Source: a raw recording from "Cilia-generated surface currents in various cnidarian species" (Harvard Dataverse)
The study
Live cnidarians of many groups (corals, anemones, corallimorpharians, zoanthids, octocorals, hydrozoans, jellyfish and others) were filmed after a concentrated suspension of fluorescent beads was applied, to trace any water movement along the body surface. There are usually three specimens or colonies per species; no treatments or controls are recorded.

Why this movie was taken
It is one recording of many in this survey, specimen #1 of Pseudocorynactis sp., a corallimorpharian (skeleton-free polyp; from general knowledge, knob-tipped tentacles around an oral disc). Bright dots, clumps or clouds are 63-75 µm beads, seen as discs when out of focus. Cilia are not labelled and no tissue stain is recorded; red and orange tints depend on the lighting. It is a magnified colour video under red fluorescence lighting, about 8.8 µm per pixel (inferred). The 300 frames are 0.1668 s apart, from 4.0 to 53.9 s of a 72 s video, with one frame in five kept and dark margins cropped. When beads were added, and the animal's orientation, are not recorded. Beads can also move by sinking, leftover flow or the animal's own movements, and can stick in mucus; whole-view shifts and focus changes can come from the camera or operator.

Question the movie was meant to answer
Do beads move relative to the polyp's surface, and if so where, in which direction and how fast?

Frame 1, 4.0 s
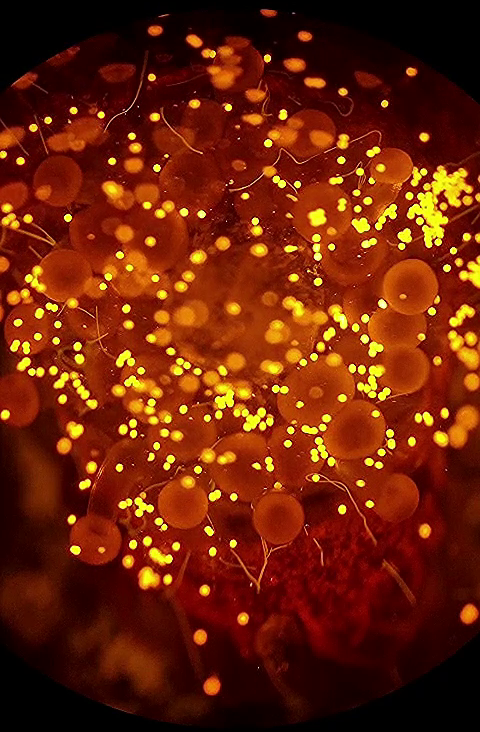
The animal is a corallimorpharian polyp, a skeleton-free relative of stony corals. Its tentacles surround an oral disc with a central mouth and end in swollen knobs, the acrospheres; in corallimorpharians these are typically packed with stinging and sticking capsules for catching prey. Cnidarian epithelia commonly carry cilia, which in other species move water and mucus over the surface to bring in food, clear sediment or thin the boundary layer. Here the beads test whether this polyp drives such a flow, and whether it runs toward the mouth, outward or along the tentacles.

The polyp appears expanded: many smooth, round knobs, roughly half a millimetre across, ring a hazy central area that is probably the oral disc and mouth, slightly out of focus. Dark, mottled tissue on one side beyond the tentacles may be the column. Beads are already spread over the disc and between the knobs, with a dense cluster at the tentacle margin, perhaps settled or held in mucus. Sharp and blurred beads together show that they lie at several depths, so some are probably suspended above the tissue. The fine threads are unidentified. One frame cannot show whether any bead is being transported, nor whether cilia are beating.

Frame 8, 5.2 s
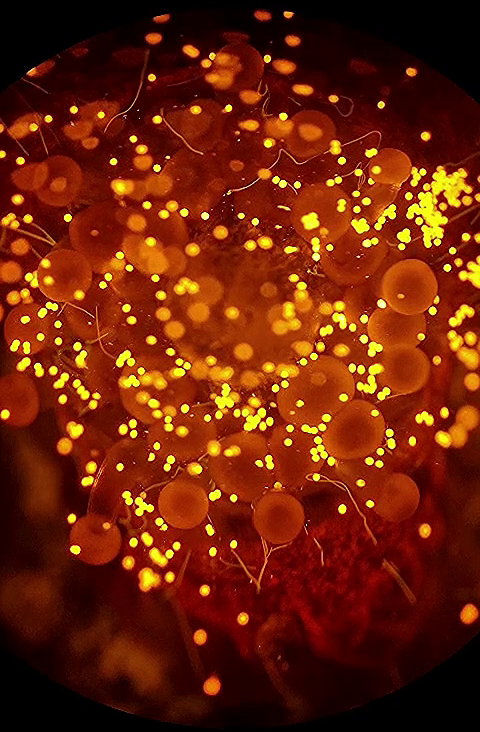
Water over the polyp's tentacle crown is converging on the oral disc while the animal itself holds still. The acrospheres, threads, most sharply focused beads and the dense marginal cluster keep their places, so neither camera shift nor contraction explains the motion; the stationary beads are probably settled or stuck in mucus.

Among the beads that do move around the disc, tracks heading inward outnumber outward ones by more than ten to one, at a median near 0.06 mm/s and up to about 0.2 mm/s. They come from the far tentacles, the column side and the flank opposite the dense cluster; few move on the cluster's own flank. Tiny bright specks between the tentacles go the same way. A clump of about four beads also starts to creep across an acrosphere toward the disc, at roughly 0.05 mm/s. Over the disc itself, strongly blurred beads instead drift away from the column and toward the dense cluster.

Uniform drift cannot aim at one centre from several sides, and sinking alone would not readily do so. Ciliary beating could, although a residual eddy centred on the polyp is still possible this early. No bead is seen entering the mouth.

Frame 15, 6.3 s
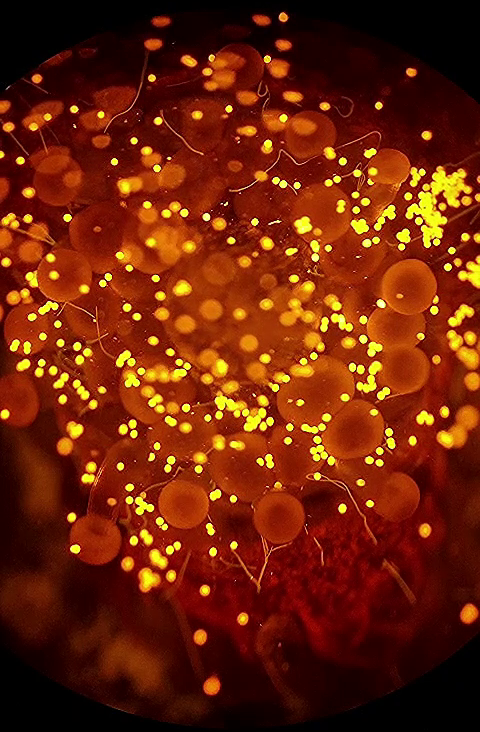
Water is still drawn from the tentacle crown toward the oral disc, past tissue that holds still: the acrospheres, fine threads and dense marginal bead cluster stay in place. Around the disc, moving beads head inward about eight times as often as outward, at a median near 0.05 mm/s, and the tiny specks between the tentacles do so even more consistently, from all sides.

Over the oral disc the picture differs. Blurred beads continue away from the exposed column and sideways toward the dense cluster, at up to about 0.2 mm/s. Above the flank opposite the cluster, the most blurred beads also run toward that cluster at roughly 0.1-0.2 mm/s. A low inflow toward the disc beneath an overlying sideways stream would explain both, if the broader blurs lie higher.

The inflow has lasted about two seconds without clear slowing, too short to separate ciliary pumping from residual stirring. Near the disc edge, the small group noted earlier has drawn into a tighter clump, possibly held by mucus, though beads at different depths could merely overlap. The four-bead clump keeps creeping off its acrosphere toward the disc. No bead visibly enters the mouth.

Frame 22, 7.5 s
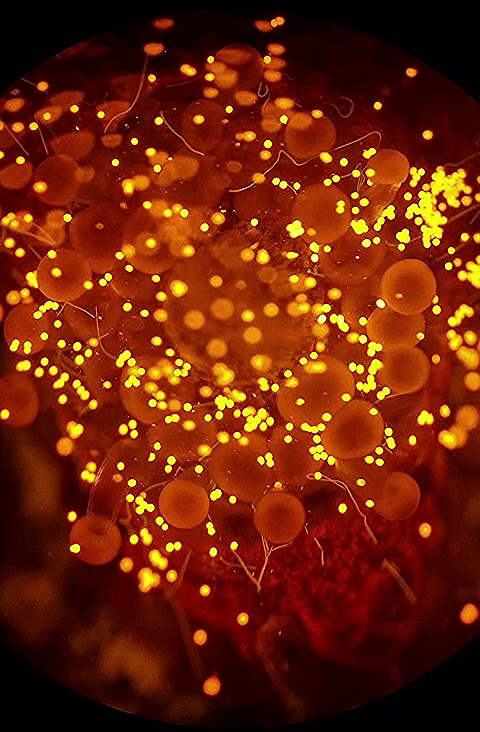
Water low over the tentacles keeps converging on the polyp's oral disc while the animal stays still. The acrospheres, threads and marginal bead cluster hold position, and most sharply focused beads are stationary, probably settled or held by mucus.

The convergence is not confined to the far side: beads from the far tentacles, the column side and the flank opposite the dense cluster all approach the disc, at a median near 0.05 mm/s, with inward tracks about seven times as common as outward ones. Over the disc, blurred beads keep moving away from the column and toward the dense cluster at about 0.1 mm/s. One very blurred object, probably out-of-focus beads, crosses the tentacles sideways and outward at roughly 0.2 mm/s.

Water that converges from most sides must turn up or down at the disc, so cilia could be drawing fluid inward along the tissue and sending it up over the centre, or down toward the mouth. Residual eddies could do the same, and the fastest motion, in strongly blurred beads away from the focal plane, need not be tissue-driven. No ingestion is visible.

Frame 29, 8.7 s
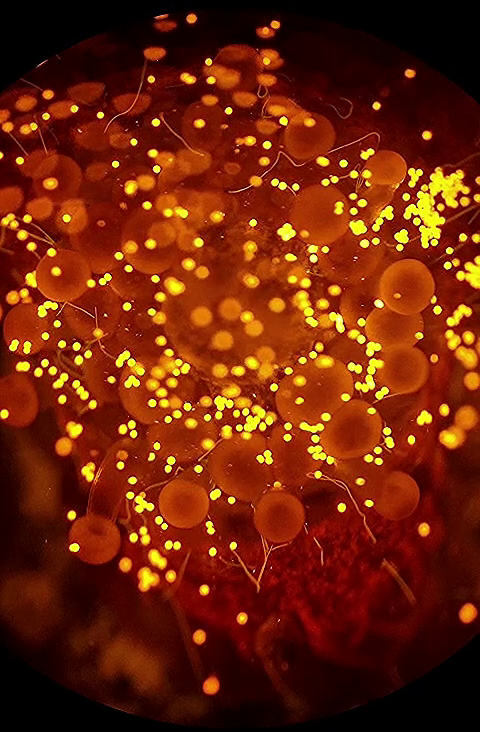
The inflow toward the polyp's oral disc persists and now shows where it ends. Beads around the disc still move inward far more often than outward, at about 0.04 mm/s, and every speck that could be followed between the tentacles along a radius goes inward. At the far edge at least two beads cross from the tentacles onto the disc at 0.1-0.13 mm/s. The acrospheres, threads and marginal cluster do not move among themselves, though the four-bead clump has by now been carried almost off its acrosphere.

Over the disc, blurred beads keep drifting away from the exposed column at about 0.1 mm/s, most also toward the dense cluster. On the dense-cluster side some beads move inward at about 0.1 mm/s beside others moving outward at 0.06-0.07 mm/s, so part of the incoming water appears to turn back there. Their differing blur suggests the two directions lie in separate layers.

Larger out-of-focus objects over the far flank, probably beads, move sideways and outward at about 0.15-0.2 mm/s, faster than those nearer focus. The radial inflow fits ciliary pumping; the faster motion farther from focus could be residual circulation. No bead visibly enters the mouth.

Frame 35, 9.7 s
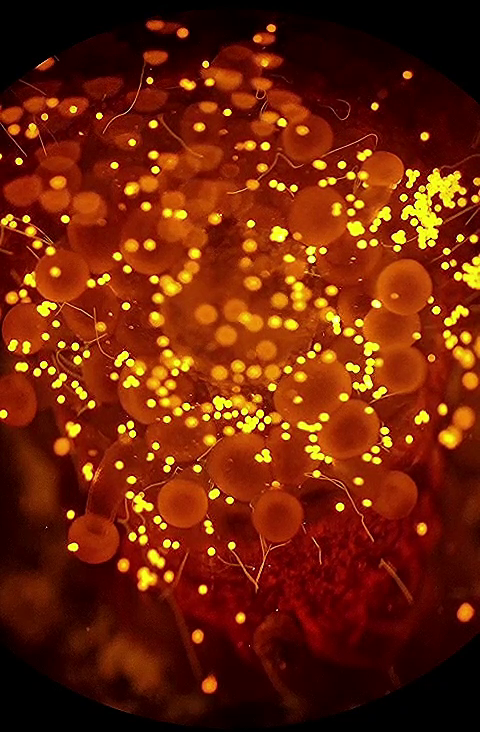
Water drawn in from the tentacles is slowing at the edge of the oral disc, where beads from both sides are collecting. On the far flank two beads move inward from the tentacles at about 0.1 mm/s, the sharper one visibly slowing, while a disc bead, probably one already turned back, moves outward to meet them at a similar speed. They now form a short chain with a stationary bead. The disc edge may be slowing or catching them in mucus, but beads at different depths could merely line up. Around the whole disc, inward tracks still outnumber outward ones about tenfold. The acrospheres and marginal cluster keep their arrangement under a small shift of the view.

Above this, large blurred objects over the far flank, probably suspended beads, move together sideways and outward at about 0.1-0.2 mm/s, while the mid-disc beads go roughly the same way more slowly. Flow driven only by cilia should be fastest near the tissue, so this gradient favours residual circulation for the outer layer, if it lies above the polyp. The slower inflow beneath, which points at the disc from several sides, is harder to explain as one eddy and fits ciliary pumping better. No bead visibly enters the mouth.

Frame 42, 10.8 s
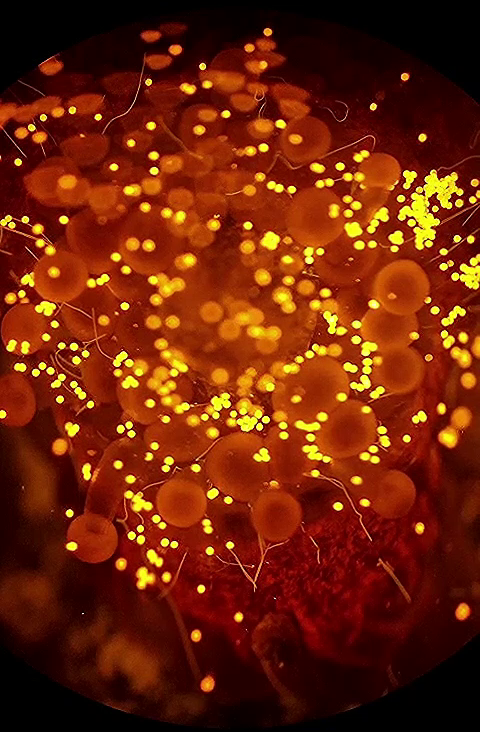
The polyp's inflow delivers a clump to the edge of the oral disc. The clump of about four beads that has been crossing an acrosphere since the first frames comes to rest at the far margin of the disc, having travelled about 0.4 mm in 7 s at a steady 0.06 mm/s. Whether it was rolled downslope, pushed by inflowing water or carried by cilia cannot be told. Elsewhere around the disc, moving beads still head inward about nine times as often as outward. The acrospheres keep their arrangement while the whole view shifts slightly.

The short chain at the far-flank edge was not at rest: its beads continue outward and slightly toward the column side at roughly 0.1 mm/s, and one appears to join the blurred clump there, which may still partly be an overlap of depths. On the dense-cluster and column sides of the disc, inward beads at up to about 0.25 mm/s pass others moving outward at 0.07-0.1 mm/s, so incoming water is turning back at the disc margin.

Over the far flank, the broadest blurs again cross the stationary tentacles at about 0.1-0.2 mm/s. This repeats the earlier depth gradient without clear slowing; its driver, cilia or residual stirring, is unresolved. No bead visibly enters the mouth.

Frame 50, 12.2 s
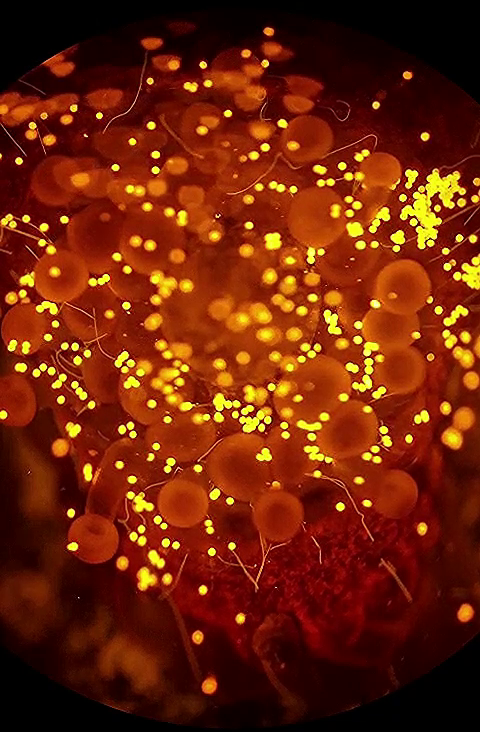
At the far-flank rim, the polyp has not firmly captured the collected beads. Two beads that overlapped there have separated: one appears to slide onto the oral disc, averaging roughly 0.2 mm/s with most of its travel late, while its partner drifts slightly outward. This weakens my earlier suggestion that mucus held this group; at least part of it was an overlap of depths, with each bead carried by a different layer of water. The four-bead clump, by contrast, stays where it stopped at the far margin.

The acrospheres and marginal cluster keep their arrangement apart from a tiny shared shift of the view, so the polyp is not contracting. Around the disc, moving beads still go inward about ten times as often as outward, at a median of 0.05 mm/s. Over the central disc, some of the most blurred beads drift sideways and away from the column at only about 0.05 mm/s. Broad blurs over the far tentacles mostly run at 0.05-0.1 mm/s, with one still near 0.2 mm/s.

Inflow over the rim could be ciliary, or the return limb of a residual eddy, though one eddy would not supply it from several sides. No bead visibly enters the mouth.

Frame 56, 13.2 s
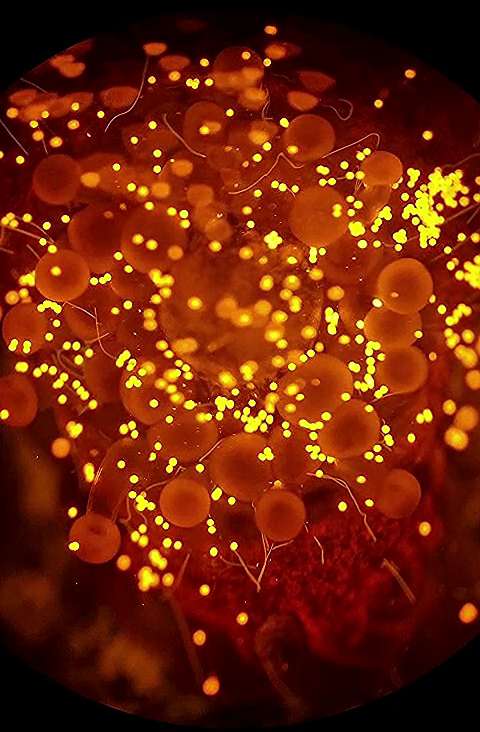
Water still carries beads from the far-flank rim onto the oral disc, but no bead keeps its speed. One, probably the one that had begun to slide inward, travels at roughly 0.3 mm/s for half a second, then slows to almost nothing well inside the rim. It may have reached a spot where the inflow turns up off the tissue or meets an opposing stream. Around the disc the inflow as a whole continues, with inward tracks about four times as common as outward ones. On the dense-cluster and column sides, sharper beads move inward at 0.15-0.2 mm/s past blurrier ones moving outward at 0.06-0.07 mm/s. This looks like water entering along the tissue and returning in another layer, short of the mouth, and no ingestion is visible.

The broadest blurs over the far tentacles, again probably suspended beads, keep crossing sideways toward the flank with the dense bead cluster, at about 0.05-0.2 mm/s. Several are slower than before, a first hint that residual circulation may be fading, though the interval is short.

The acrospheres hold their arrangement apart from a small shift of the whole view. The focus begins to change here too, so differences in blur before and after need care. Beads lying over two acrospheres stay put, perhaps stuck to the surface.

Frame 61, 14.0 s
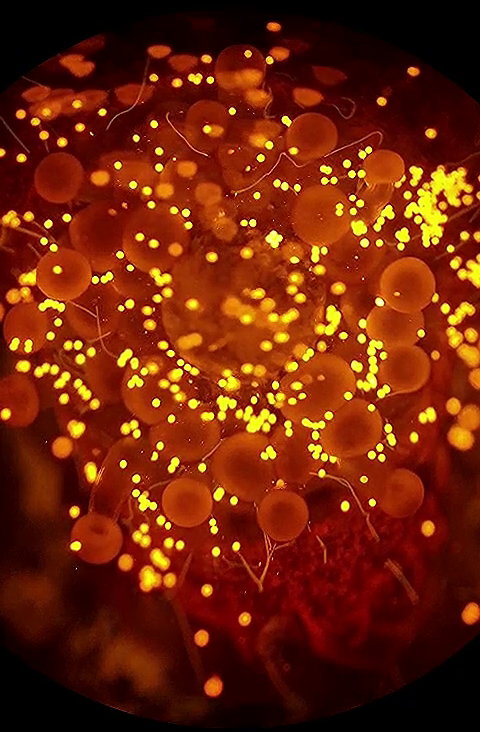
Water keeps entering over the far rim of the polyp's oral disc, so this inflow is a repeated path and not a single stray bead. One bead slides from the rim onto the disc at roughly 0.4 mm/s before becoming hard to separate from the central group. Another moves inward at about 0.15 mm/s, fastest in the middle of the interval. Such unequal speeds probably mean they ride at different depths. Neighbouring disc beads creep sideways at only 0.05-0.07 mm/s.

Over the far tentacles, broad blurs, probably suspended beads, continue the opposite way sideways, toward the dense cluster, at about 0.05-0.15 mm/s. They show no clear further slowing, so my hint that residual circulation was fading gains little support.

The acrospheres and the beads lying on them shift together with the whole view, so the polyp is not contracting. Opposing layers could be ciliary inflow beneath a residual eddy, or one recirculating eddy alone. No bead visibly enters the mouth.

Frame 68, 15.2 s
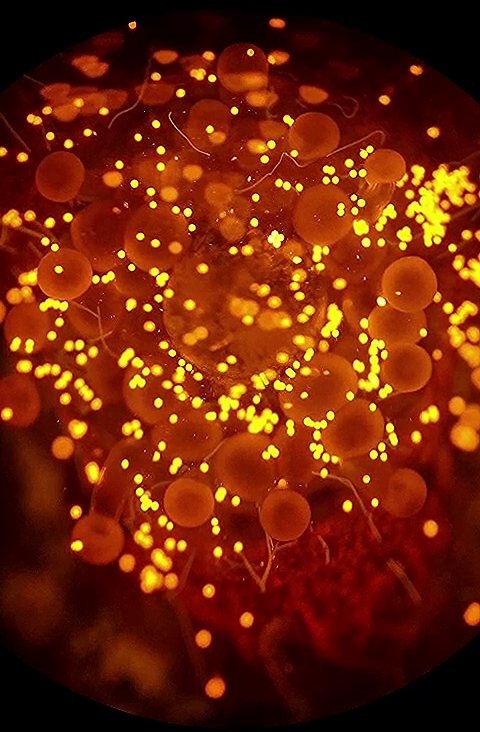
Water still carries beads across the far rim toward the polyp's oral disc, now along at least two separate paths. One bead leaves a stationary neighbour at the rim and travels about 0.3 mm toward the disc, at roughly 0.25-0.3 mm/s. Another crosses farther onto the disc, slowing from about 0.2 to under 0.1 mm/s. The slowing inside the rim repeats earlier paths, which makes a local cause more likely: drag near the tissue, or a meeting with the opposing stream, since several mid-disc beads still creep away from the column at about 0.05 mm/s.

Broad blurs over the far tentacles, probably suspended beads, continue sideways toward the dense cluster at about 0.05-0.15 mm/s, slower nearer the disc. The acrospheres and most beads on or between them stay put, so contraction does not drive the inflow.

Recurrence at one place would suit ciliary inflow, but a persistent eddy would also repeat there. No bead visibly enters the mouth.

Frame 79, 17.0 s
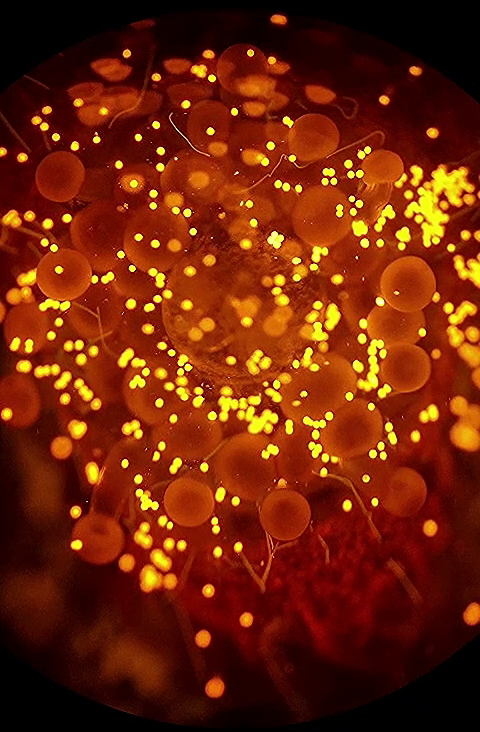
Water over the polyp's oral disc is turning back on itself: beads enter from the rim, slow, and return outward instead of running to the mouth. A small group near the column-side rim moves inward at about 0.06-0.1 mm/s while others beside it go outward at nearly the same speed. On the dense-cluster side, sharper beads slide inward and blurrier ones drift out toward the rim at about 0.07 mm/s. Several bead paths there now curve round within roughly 0.4 mm of the disc centre, so the spreading over the disc and the inflow at its edge are limbs of the same loops.

The inflow over the far rim remains strong in the finest tracers: tiny specks between the far tentacles stream toward the disc at about 0.07 mm/s, with hardly one going the other way, although few beads ride with them.

Over the far tentacles, a blurred bead drifts toward the disc at about 0.1 mm/s until it overlaps a sharp, stationary one. They plainly lie at different depths, so overlap alone is poor evidence of mucus capture.

The acrospheres hold still, so the polyp is not driving this by contraction. Loops that sit at the disc margin are what cilia working against the tissue could produce, but a layered residual eddy remains possible. No bead visibly enters the mouth.

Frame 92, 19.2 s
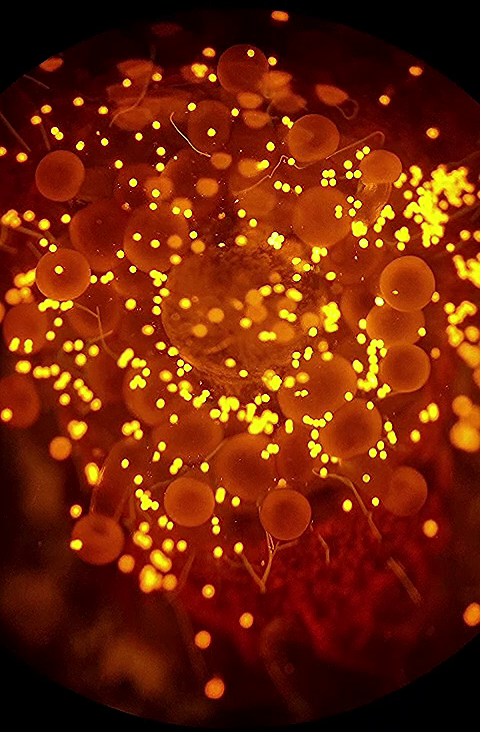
Two standing eddies now show at the margin of the polyp's oral disc on the dense-cluster side, one toward the far tentacles and one toward the column. In each, sharply focused beads slide from the rim onto the disc at about 0.1-0.25 mm/s, slow roughly 0.4 mm short of the disc centre, then swing round and drift back to the rim at about 0.05-0.07 mm/s. A loop spans only 0.2-0.5 mm. The central blurred beads loosen and drift more slowly, two of them away from the column, while the acrospheres and beads settled between them hold still.

Over the far rim, a sharply focused speck, too small to be a bead, runs inward along the tissue, averaging about 0.25 mm/s and peaking near 0.5 mm/s at the disc edge. Fast inward motion in the sharper layer and slow outward return in a blurrier one fits flow driven along the tissue, with a return away from it. In a reef coral, ciliary beating makes vortices of about this size, 0.2-0.5 mm, which vanish when the cilia are arrested (PMC7200650). No arrest was tried here, so a residual eddy is not excluded.

Broad blurs over the far tentacles still slide toward the dense cluster at about 0.1 mm/s, so that circulation persists. No bead visibly enters the mouth.

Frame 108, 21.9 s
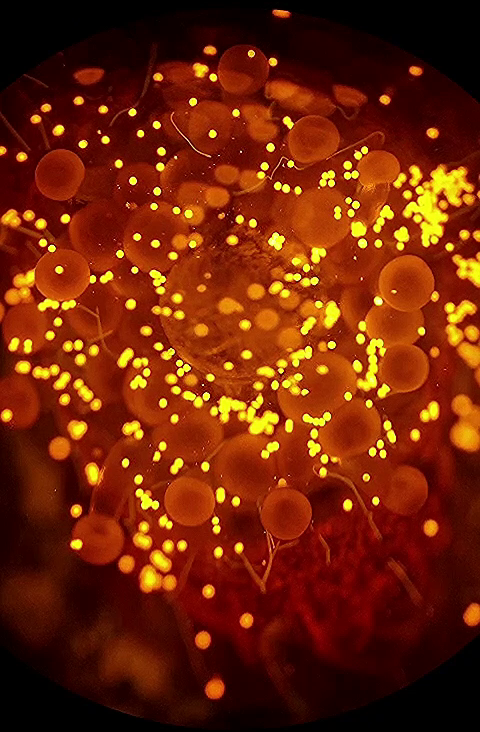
Water still flows inward over the far rim of the polyp's oral disc along a repeated path. A second sharply focused speck follows almost the route of the earlier one, crossing from the tentacles onto the disc at roughly 0.3 mm/s on average and peaking above 0.4 mm/s at the disc edge, as its predecessor did. Many tinier specks between the far tentacles head the same way, about three inward for each one outward. The acrospheres and settled beads stay put, so contraction is not moving them.

The two eddies on the dense-cluster side of the disc continue, with beads moving in and back out at about 0.05-0.07 mm/s. Above the far tentacles, several broad blurs approach the disc at about 0.05-0.06 mm/s, while outer ones still run sideways toward the dense cluster at about 0.08-0.15 mm/s. On the disc, a blurred bead drifts away from the column and toward that cluster at about 0.06 mm/s.

Viscosity should damp stirring on the scale of these small loops within a second or so, so something must be maintaining them. Cilia on the disc and tentacle bases are the likeliest local source; larger-scale or thermal motion in the dish could feed the outer drift. No bead visibly enters the mouth.

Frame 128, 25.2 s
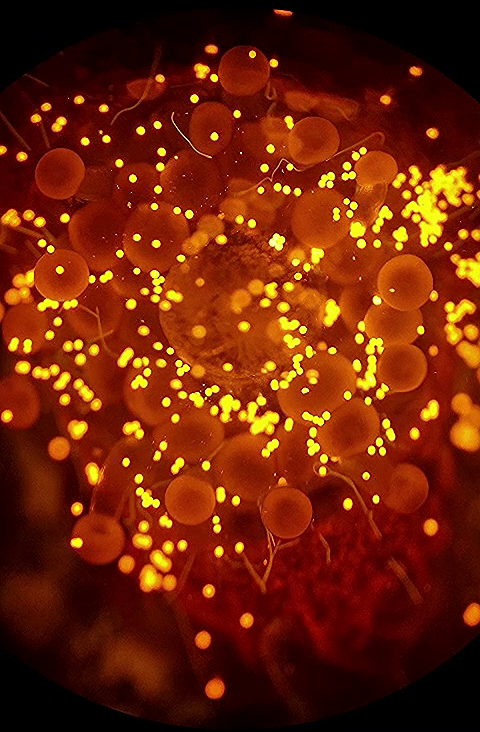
The polyp's disc margin keeps its two eddies turning on the dense-cluster side, where beads slide inward at about 0.08-0.11 mm/s and return outward at 0.06-0.08 mm/s. Individual beads can now be seen to go round instead of passing through, so the loops retain particles near the disc edge.

At the far rim the water moves as two opposed layers. Several blurred beads drift together toward the dense-cluster flank and slightly onto the oral disc at about 0.06 mm/s, while farther out a broader blur runs the same way faster, at about 0.1-0.2 mm/s. Just beside them, sharper beads creep the opposite way along the rim at about 0.035-0.055 mm/s. The blurred beads show as translucent veils over the acrospheres, which suits water above the tissue, and the acrospheres clear as the veils thin; settled beads keep the same sharpness, so this is not a refocus. Speed in this upper layer increases away from the polyp, as expected if outside circulation drives it.

The eddies at the margin do not follow that gradient: they are confined to the edge of the tissue, which favours a local, ciliary source. The acrospheres keep their arrangement, so contraction is not responsible, and no bead visibly enters the mouth.

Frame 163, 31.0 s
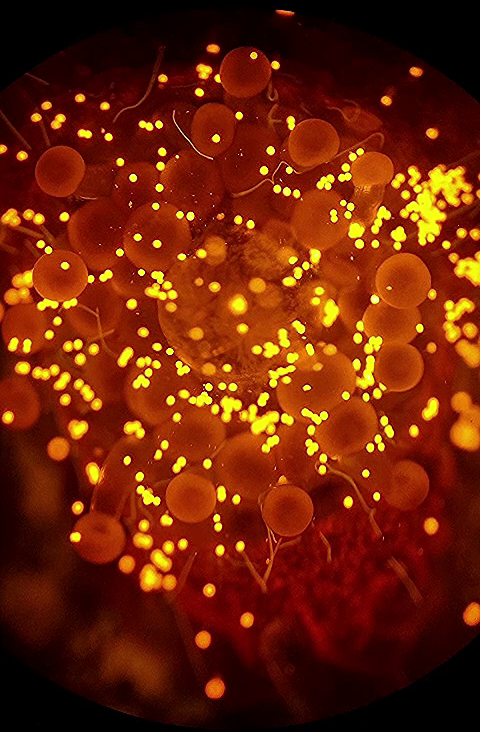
The inflow over the far rim sweeps a whole clump onto the polyp's oral disc. The four-bead clump, which had rested at that margin since about 11 s, begins to move at about 26.5 s, accelerates to roughly 0.5 mm/s and stops near the disc centre by about 28.5 s, after some 0.6 mm. It turns blurred on the way, so it has changed depth, either down toward the mouth or up onto a raised centre. It remains visible there, so swallowing is not shown.

The surge is not peculiar to the clump. A single bead crosses the same rim within the next two seconds, also peaking near 0.5 mm/s, as specks did earlier. The clump was therefore probably held, then released into a standing stream that is fastest at the disc edge; a slope may have helped. A neighbour outside that path only creeps along the rim at about 0.045 mm/s.

The two eddies on the dense-cluster side keep turning at about 0.07-0.09 mm/s, and more beads collect in the one toward the column. The acrospheres keep their arrangement, so no visible contraction pushed the beads. Broad blurs still drift toward the dense cluster, uncovering one acrosphere.

